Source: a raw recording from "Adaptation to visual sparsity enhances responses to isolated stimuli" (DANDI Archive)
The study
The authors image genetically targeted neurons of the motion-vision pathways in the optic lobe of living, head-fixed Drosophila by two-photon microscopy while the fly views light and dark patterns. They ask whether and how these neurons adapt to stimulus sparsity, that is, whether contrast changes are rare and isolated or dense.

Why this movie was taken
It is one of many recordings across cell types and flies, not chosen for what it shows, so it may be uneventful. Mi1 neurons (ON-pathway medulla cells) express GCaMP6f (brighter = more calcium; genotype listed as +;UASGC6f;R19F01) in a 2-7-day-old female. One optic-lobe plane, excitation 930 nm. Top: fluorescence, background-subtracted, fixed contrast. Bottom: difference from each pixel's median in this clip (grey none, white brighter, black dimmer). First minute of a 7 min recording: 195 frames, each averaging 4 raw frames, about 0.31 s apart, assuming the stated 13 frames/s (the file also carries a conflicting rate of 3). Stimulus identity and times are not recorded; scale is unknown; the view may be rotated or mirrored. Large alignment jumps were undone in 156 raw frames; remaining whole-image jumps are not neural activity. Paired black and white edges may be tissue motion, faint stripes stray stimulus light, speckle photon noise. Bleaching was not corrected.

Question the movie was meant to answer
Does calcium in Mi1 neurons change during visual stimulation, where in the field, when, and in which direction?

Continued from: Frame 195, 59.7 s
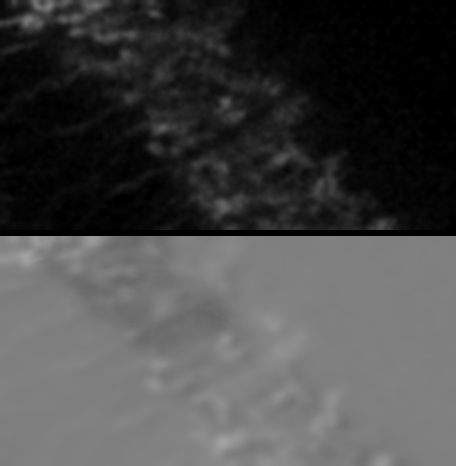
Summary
Mi1 neurons carry brightness increases, column by column, through the medulla to T4. From other work, L1's glutamate inhibits Mi1 and light relieves this, so Mi1 depolarises and calcium rises, though parallel GABAergic routes contribute [PMC6845231]. Here GCaMP6f reports that calcium in arbors of neighbouring columns, probably within one layer.

Mi1 calcium rose in all columns nearly at once at 0.3 s and again at 4.3-4.6 s, falling between to about half the clip median. From 7.4 s the columns responded in nine ordered waves of alternating direction. Waves ran from the leading columns to the far tip at about 7.7, 20.0, 32.0, 44.4 and 56.4 s, and from the far tip to the leading columns at about 13.0, 25.5, 37.5 and 49.9 s. Each crossed the sampled band in about half a second, each column staying bright for about half a second to a second; waves of the same direction recurred about every 12 s. Between waves small groups of columns rose separately, as at 22.8-29.2 s. Calcium was also raised for longer, from about 8 to 20 s, most in the leading columns, and again moderately at 39-44 s. A bright edge or bar moving back and forth would fit the waves, but this is a guess.

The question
Yes: Mi1 calcium changes, rising transiently in arbors and entering neurites along the band, while the process-free side stays dark. The strongest evidence is the frames at 31.7-32.3, 37.2-38.2 and 56.0-56.6 s, where recognisable varicosities brighten and fade in order. Another fly's Mi1 recording of the same length shows the same two broad rises and alternating waves at the same times: the two whole-field traces correlate at 0.92 with no delay, and at 0.26 or less when shifted by 25 frames or more. Two flies would not share this timing through brain movement or spontaneous activity, so a common stimulus programme almost certainly drives it. Stimulus identity and times are still missing, so ON preference, response delay and adaptation to sparsity cannot be judged. The clip median is not a resting level: signal was lowest, about half of median, at 2.5-4 and 6-7 s, so falls to median say nothing about decreases below rest. Bleaching was uncorrected, and movement clouds some steps, notably at 13.2, 25.2 and 59.4-59.7 s.

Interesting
1. The same Mi1 columns respond strongly to waves in both directions. This suggests stimuli moving in opposite directions and no strict direction selectivity in Mi1, as expected if T4 builds direction from non-selective inputs [PMC6917495]. I am confident of the orders, less so of the cause. Mapping each column's receptive field, then showing bars in known directions, would test it.

2. Calcium decayed more slowly after the first rise (time constant about 0.9 s) than after the second or the later waves (about 0.4-0.5 s), and the other fly shows the same contrast (0.6 against about 0.3-0.4 s). Stimulus duration could explain this, as could faster return of inhibition or adaptation. I am unsure. Repeating identical brief and long steps in sparse and dense sequences would separate these.

3. Calcium between waves was about 0.5 of median before 7 s, at or above median at 8-19 s, and about 0.75 from 21 s, falling as the wave at 20 s ended. The other fly shows a similar raised period and drop, so plane shifts or bleaching are unlikely to explain all of it. Changed background input or slow adaptation could. I favour changed input, weakly; the stimulus record, with a calcium-independent marker for focus, would decide.

